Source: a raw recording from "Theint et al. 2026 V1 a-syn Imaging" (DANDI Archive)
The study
Lewy body dementias involve alpha-synuclein aggregates in cortical neurons and impaired visual perception. Thy1-jRGECO1a mice were injected in primary visual cortex (V1) with alpha-synuclein pre-formed fibrils, which seed aggregates, or a control solution, then imaged awake through a cranial window over the following months.

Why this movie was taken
It is one of many recordings of spontaneous and visually evoked activity. Mouse 458, awake and head-fixed, upper layers of V1, 6 months after injection; the file does not say which injection. Two-photon imaging of jRGECO1a, a red calcium indicator that brightens when neurons and their processes fire; aggregates are not reported. Left: fluorescence. Right: dF/F in the same field against each pixel's 30th percentile, black 0% to white +73%; faint flickering grain is photon noise. By protocol, gratings in one of 8 directions were shown to the opposite eye for 1 s, with 3 s of gray between; onset times and directions are not in the file. Excerpt of 59.6 s, 150 frames, 0.4 s apart (4 raw frames averaged at 10 Hz). Pixels 1.1 µm. Frames rigidly aligned; motion in depth remains; bleaching not corrected. Fixed contrast.

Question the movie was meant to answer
Which neurons in this field change their calcium signal during grating presentation, when, and how strongly?

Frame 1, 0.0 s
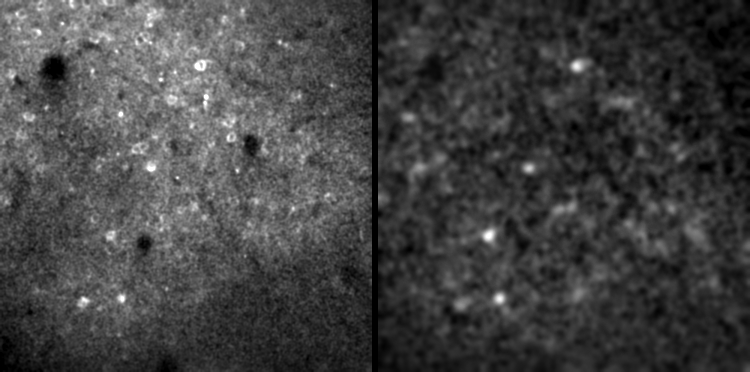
Excitatory neurons in the upper layers of mouse V1 fill this field, most of them probably pyramidal cells, since the Thy1 promoter drives jRGECO1a mainly in those. The indicator sits in the cytoplasm, so many somata appear as small rings around unlabelled nuclei, while the haze between them is neuropil, the mesh of dendrites and axons. The round dark gaps are probably blood vessels passing through the plane. When a neuron spikes, voltage-gated channels admit calcium, jRGECO1a binds it and brightens, then fades as calcium is cleared. In V1 of other Thy1-jRGECO1a mice, under anesthesia, half the signal was lost in 0.11 to 0.18 s [PMC6181368], so a short burst may fill only one or two of these 0.4 s frames. In healthy V1, each cell fires best to particular grating orientations or directions, so a given grating should recruit only a subset. The experiment asks which cells respond here, six months after an injection that may or may not have seeded alpha-synuclein aggregates.

At this moment activity is sparse. Four somata stand clearly above their own baselines, one in the upper part of the field and three scattered toward the lower left, with a weaker neighbour beside the lowest. Most other cells, including several with bright resting rings, show little dF/F, so resting brightness does not equal firing. Neuropil is only faintly patchy. One frame cannot separate a grating response from spontaneous firing.

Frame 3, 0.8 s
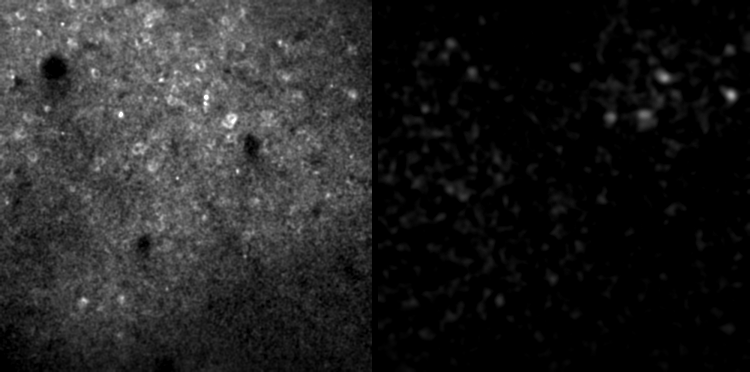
The first few cells fall back toward rest while others light up, and the neuropil quiets across the field. By 0.4 s the two middle active somata have almost lost their signal, the upper one has faded and the lowest is dimmer but still active. A neuron in the upper right brightens sharply at 0.4 s, as a burst of spikes would produce, and is gone by 0.8 s. That fits jRGECO1a in these mice, which can lose most of a short burst's signal within one 0.4 s frame.

By 0.8 s the field is about 16% dimmer than at the start, with neuropil and most somata back at or near their resting level together. Fine structure stays sharp and in place, so this is more probably shared activity ending than tissue leaving the focal plane, although a small depth shift cannot be excluded. Some cell rings weaken too, as they should when calcium falls, because their brightness also depends on calcium. The four or so somata now raised in the upper right stand out against quiet neuropil, so they are probably firing. None of this can yet be tied to a grating.

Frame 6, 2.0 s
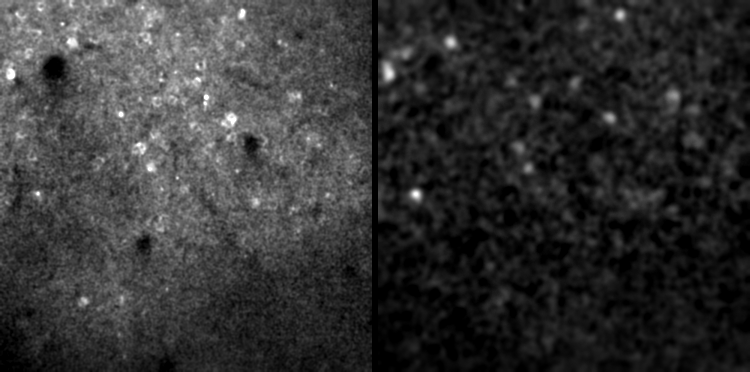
Individual neurons now fire in succession, some of them again, and by 2.0 s more of them are active together. At 1.2 s the upper-right neuron that fired at 0.4 s flares a second time, and the lowest of the cells active at the start, near the bottom left, rises again beside a quiet neuropil. Both fall by more than half in one frame, as expected when a short spike burst admits calcium and the cell then clears it; the upper-right one is up slightly again at 2.0 s. At 1.6 s a cell at the left edge and another below it join; both are still strong at 2.0 s and the lower one has climbed, so they must have kept firing, given how fast this indicator fades. A mid-field soma, faint at 1.2 s, also stays raised.

At 2.0 s a cell beside the large vessel and one at the top switch on, with several weaker neighbours. Neuropil rises modestly over most of the field, which may reflect shared synaptic and axonal activity, perhaps grating-driven or arousal-linked. The tissue stays in register, so refocusing is an unlikely cause. Without onset times, a grating response remains unproven.

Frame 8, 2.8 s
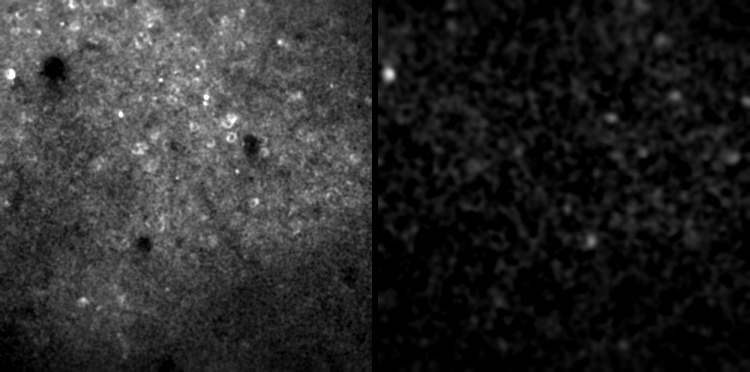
The group of neurons raised at 2.0 s loses its signal almost together, leaving sparse activity. By 2.4 s the cells at the top, beside the large vessel and in mid-field have mostly dropped out, and the strong cell below the left-edge one is faint, then gone by 2.8 s. The end of spiking and calcium clearance are enough to explain this, because jRGECO1a in these mice can shed most of its signal within one frame. Neuropil falls too, while the tissue stays in register, so the rise at 2.0 s was probably a short shared event rather than a change of focus.

The left-edge cell nearly disappears at 2.4 s and is strong again at 2.8 s, most simply a second burst. A right-edge soma peaks at 2.4 s and fades, while one below mid-field appears at 2.8 s, perhaps firing separately. No clear grating-locked group emerges in this short stretch.

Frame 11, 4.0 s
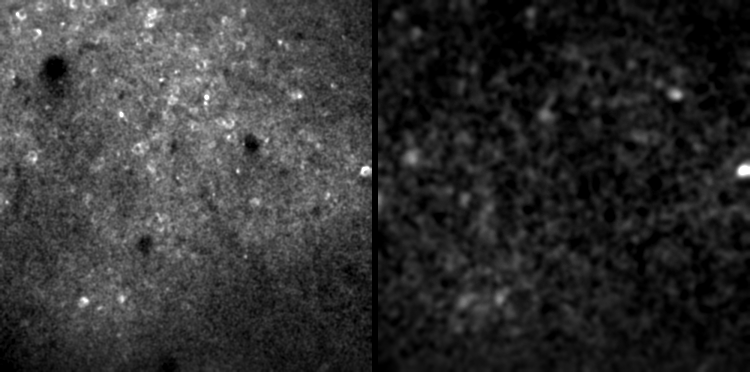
Firing stays sparse and staggered, but one upper-right neuron now keeps firing. It is faint at 2.8 s, jumps by 3.2 s and stays raised through 4.0 s while cells around it come and go. It is the same neuron that flared at 0.4 and 1.2 s, and because the indicator fades within about a frame, a signal held this long means calcium kept entering. At the right edge, another soma is modestly raised at 3.6 s and becomes the strongest in the field at 4.0 s. Its neighbours show no matching rise, which favours a spike burst.

The left-edge cell loses about half its signal by 3.2 s and is quiet by 3.6 s, while a cell below it starts at 3.2 s, peaks at 3.6 s and persists. Two somata at lower left are modestly raised at 4.0 s. Neuropil lifts broadly at 3.2 to 3.6 s, then falls by about a third. Some rings by the mid-field vessel weaken while the fine structure holds, so those cells are probably just returning to low calcium. The shared lift may be synaptic and axonal activity, but the staggered cell onsets do not yet identify a grating response.

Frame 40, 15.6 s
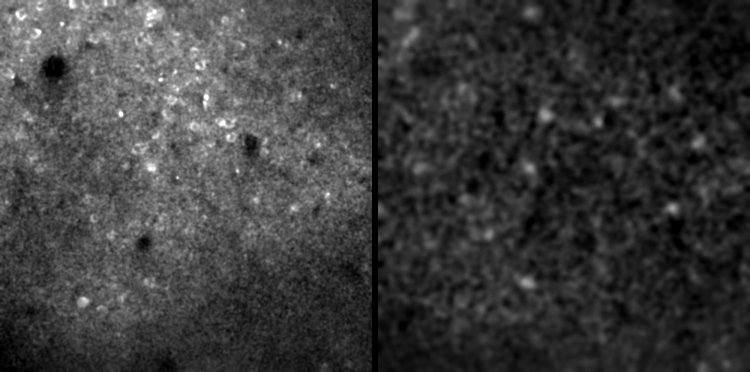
The network settles into a slow shared rhythm while a mostly different, weaker set of neurons is active. Neuropil rises to a peak at about 7.2 to 7.6, 11.6 and 15.6 s, following the lift at 3.6 s, and is very low at 13.6 to 14.0 s. Four peaks about 4 s apart match the grating cycle, so shared visual drive is likely, although movement or arousal linked to the stimulus could do the same. In mouse V1, neuropil responds to moving gratings more reliably than nearby somata [PMC5519560]. The tissue stays in focus through peaks and trough, which argues against depth motion.

Two neighbours beside the mid-field vessel flare weakly together at 6.8 to 7.2 s, and the upper one strongly alone at 8.8 to 9.2 s. An upper-mid neuron fires strongly from 11.2 s and stays up to 12.0 s, when a cell near the mid-field vessel joins; both are quiet by 12.8 s. Two lower cells flash at 13.2 s only, probably short bursts.

By 15.6 s the right-edge soma is back at baseline and about six scattered cells are modestly raised, including one left of the mid-field vessel that was also raised at 4.0 s and began this rise by 15.2 s.

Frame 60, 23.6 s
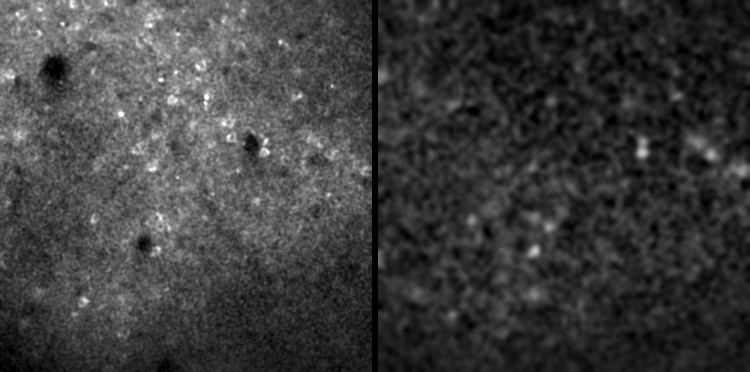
The strongest firing so far moves from one neuron to a neighbouring pair while the shared rhythm continues. The upper-mid neuron seen at 11.2 to 12.0 s fires again, very strongly, at 18.8 to 19.2 s and is fading by 19.6 s. Then two neurons beside the mid-field vessel fire one after the other: the upper flares at 20.8 s, dims by 21.2 s and is near baseline at 21.6 s, and its neighbour rises a little at 22.0 s and peaks at 22.4 s along with a cell in the upper field. The pair's rings stay visible as dF/F falls, and the 22.4 s peak comes while neuropil is very low, so spike-driven calcium entry and clearance explain these signals. The offset peaks show that adjacent cells need not fire together.

By 23.6 s all of these are quiet and a different, weaker set is raised: two small cells on the vessel's other side, several toward the right edge and some near the lower vessel.

Neuropil is raised at 19.6 s, low from 20.8 to 22.4 s and raised again by 23.2 to 23.6 s, keeping the 4 s spacing, with one extra peak at 16.4 s. The steady timing strengthens the case for shared visual drive. Focus holds, so depth motion is an unlikely cause, but stimulus-linked movement or arousal could still contribute.

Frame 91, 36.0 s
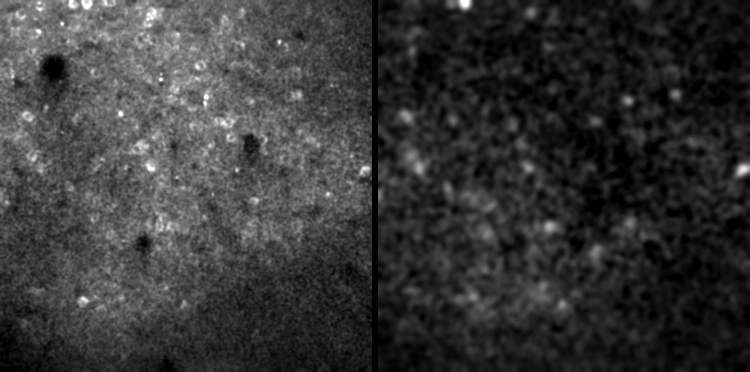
The excitatory network keeps its slow rhythm while individual neurons fire briefly on their own schedules. Neuropil peaks at 27.6, 31.6 and 35.6 s, so it rises in every cycle after the one at 23.6 s. It is nearly dark from 24.4 to 25.2 s, at 28.4 to 29.2 s and from 32.4 to 34.4 s. The unbroken beat makes a link to the gratings very likely; shared visual drive is the simplest form, but stimulus-linked movement or arousal remains possible.

A cell at mid-height, left of the mid-field vessel, fires with the peaks near 24.4 and 31.6 s, so it is a good candidate for a stimulus-linked neuron. One low in the left field peaks at 31.2 s.

The pair beside the mid-field vessel is almost silent from 24.4 to 29.2 s, then fires in the opposite order to before: the lower cell peaks at 34.4 s and the upper at 35.2 s. The lower one brightens alone against dark neuropil, so a spike burst is likely. The changed order suggests neither simply drives the other. Another cell flashes at 35.6 s and is weak by 36.0 s.

By 36.0 s, cells at the top and right edges lead; the right-edge one is the soma that led at 4.0 s. A soma near the lower vessel is raised, as at 23.6 s, so it may share the recurring drive. Cells on the left gain dF/F while focus holds, so they are probably firing too.

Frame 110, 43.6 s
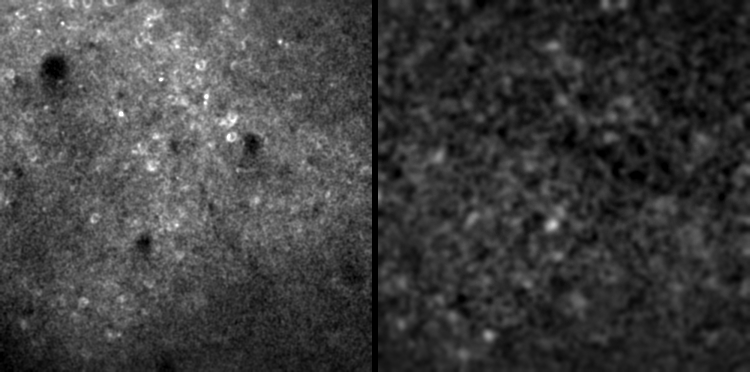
The network goes through another two roughly 4 s cycles, and some neurons follow it while others do not. Neuropil is raised at 39.6 s, fades at 40.0 s, stays near or below baseline from 40.8 to 42.4 s and rises again at 43.6 s, after being high through 36.8 s. The steady match to the grating cycle strengthens stimulus linkage. Fine structure holds through the rise at 39.6 s, so refocusing is an unlikely cause there. That rise is strongest in the lower field, as at 19.6 s, which could mean that some gratings or parts of the visual field drive one side more.

A soma beside the lower vessel is raised most strongly at 36.0 s and again, more weakly, at 39.6 and 43.6 s, so it is a candidate grating-responsive cell. The cell left of the mid-field vessel is also up at 39.6 to 40.0 s, again with the neuropil.

The mid-field pair keeps a different timing. The upper cell flares at 36.8 s, and the lower one at 37.6, 39.2 and 43.2 s, the last against low neuropil and much weaker by 43.6 s, though its ring remains visible. That favours brief bursts. The lower cell's peaks at 22.4, 34.4, 39.2 and 43.2 s all preceded neuropil peaks by about 0.4 to 1.2 s, perhaps reflecting a consistent phase in the cycle.

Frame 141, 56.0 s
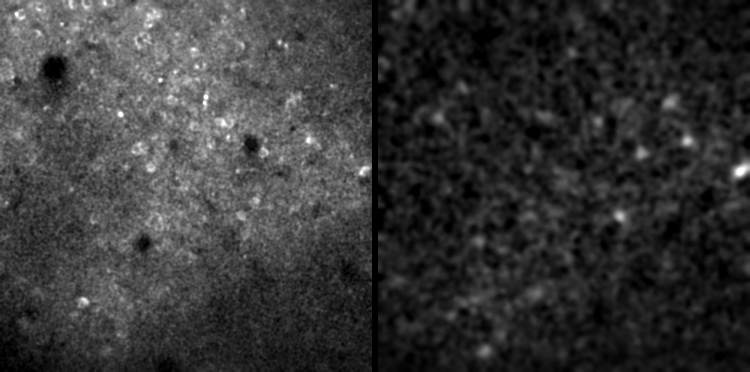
The excitatory network passes through its largest surge so far and then three more cycles, with different neurons active in each phase. At 45.2 to 45.6 s, between two beats of the rhythm, neuropil rises to about 21% above rest and both cells of the mid-field pair flare together at 45.6 s. Image structure is slightly disturbed at 45.2 s, so movement, and the arousal that goes with it, may lie behind this event.

The regular beat continues: neuropil peaks at 47.6, 51.6 and 55.6 to 56.0 s, with near silence at 48.8 and again at 52.4 to 52.8 s. The cell left of the mid-field vessel is strong at 47.6 to 48.4 s, once more on the beat. The pair's rings fade as neuropil recovers at 55.6 s, but other structure stays sharp, so their calcium has probably just fallen.

In the dark phase, the upper cell of the pair flares at 53.2 to 53.6 s and another neuron in the upper-mid field joins at 53.6 s. The pair cell falls sharply by 54.0 s while the other stays strong, then fades by 54.4 s. Spike bursts fit best, since the neuropil is dark.

At 56.0 s the right-edge soma seen at 4.0 and 36.0 s leads, each time one frame after the expected neuropil peak, and two cells beyond the vessel persist from 55.6 s. The candidate beside the lower vessel is not clearly raised: it may prefer another grating direction or respond unreliably.

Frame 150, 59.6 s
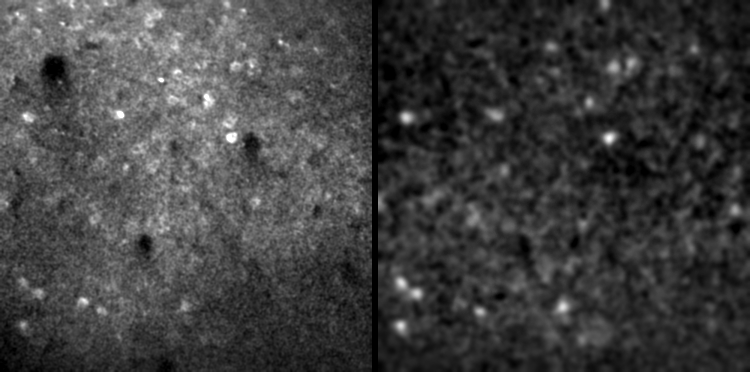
An off-beat surge breaks into the network's 4 s rhythm, then the expected rise returns. Neuropil goes dark at 56.8 s and climbs at 57.2 to 57.6 s to about 21% above rest, more than a second off the beat; the next rise, at 59.2 s and strongest in the lower field, comes close to its expected time of 59.6 s. The surge therefore looks added to the rhythm rather than a sign that the rhythm is false. Arousal or movement could produce it: from about 57 s the fine structure matches the rest of the movie less well, and at 58.8 to 59.2 s the lower field shifts sideways by more than a micrometre. Here, unlike before, tissue motion probably contributes to the changes in signal.

Three neighbouring cells near the large vessel flare during the surge and have largely faded by 58.4 s. A separate neuron above them becomes strong at 58.0 s and stays so as neuropil falls, favouring a spike burst. A cell to the right of the lower vessel stays raised from 57.6 to 58.4 s.

By 59.2 s activity shifts to the left and lower edges, where several cells persist; some may have moved into view. At 59.6 s the lower mid-field pair cell fires with or just after the neuropil rise, an exception to its more usual timing before it. Without stimulus times, cells can be tied to the 4 s cycle but not to a particular grating.

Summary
Excitatory neurons in upper V1 fire sparsely here, on top of a shared rhythm. Spikes admit calcium, jRGECO1a brightens, and the signal usually fades within one to three frames; half-decay in V1 of other Thy1-jRGECO1a mice was 0.11 to 0.18 s, under anesthesia [PMC6181368]. Activity passes between changing sets of scattered cells: four stand out at 0.0 s, a few at 2.8 s, about six weaker ones at 15.6 s, and a larger group, including several at lower left, at 59.6 s. The best-supported spiking is in the pair beside the mid-field vessel: the upper cell flares near 9, 21, 37, 45.6 and 53 s, the lower near 22.4, 34.4, 37.6, 39.2, 43.2, 45.6 and 59.6 s.

Neuropil rises in every 4 s cycle, peaking within about 0.4 s of 3.6, 7.6, 11.6 s and so on to 59.6 s, with extra rises at 16.4, 45.2 and 57.6 s. The beat explains about 37% of the variance in field brightness and is absent from two spontaneous recordings of this mouse. Visual drive is the likely cause; stimulus-linked movement or arousal could add to it. Focus holds until about 57 s, apart from a slight disturbance near 45 s, so depth motion does not explain the rhythm. Vessel interiors brighten slightly too, so out-of-focus or screen light may contribute to the haze. Neither aggregates nor their effects can be judged.

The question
The movie answers partly. Onsets and directions are missing, but the 4 s beat gives a clock. After local background is subtracted, about a quarter of the 110 most active spots, mostly somata (30), keep a consistent phase in the 4 s cycle; at neighbouring periods 0 or 1 do. Many peak with the neuropil or one frame later: the cell left of the mid-field vessel (0.0, 15.6, 24.4, 31.6, 40.0 and 47.6 s), the right-edge soma (4.0, 36.0, 48.0 and 56.0 s) and, more weakly, the cell beside the lower vessel (23.6, 36.0, 39.6 and 43.6 s). These are the best candidates for grating responses. Others peak elsewhere in the cycle. The strongest cells, including the mid-field pair, the upper-mid cell (11.2 and 18.8 s) and the left- and right-edge cells, approach or reach the +73% display limit; most others rise less. Tuning to direction cannot be assigned.

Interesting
1. The pair cells prefer different parts of the cycle. The upper one fires mostly 1.2 to 1.6 s after the neuropil peak, the lower one mostly 0.4 to 1.2 s before the next. If the neuropil peak marks the grating, the upper cell may respond around its end and the lower one during gray. Moderate confidence in the timing, low in the meaning; both have exceptions. Test by aligning traces to stimulus times.

2. The cell left of the mid-field vessel is stronger in every second cycle from 0.0 to about 48 s, near 8 s apart, and weaker between, but not at 55.6 s. It may prefer some directions, or adapt and recover. Low confidence: I noticed this afterward. Test with the direction sequence and repeats in shuffled order.

3. The pair sometimes fire apart (20.8 and 22.4 s) and sometimes together (about 7 and 45.6 s), and both are nearly silent from about 24.5 to 29.5 s, when focus holds. Shared input with different tuning, and lower arousal, inhibition or non-preferred gratings in the silence, could explain this. Low confidence. Test with pupil and running records, tuning curves and paired recordings.

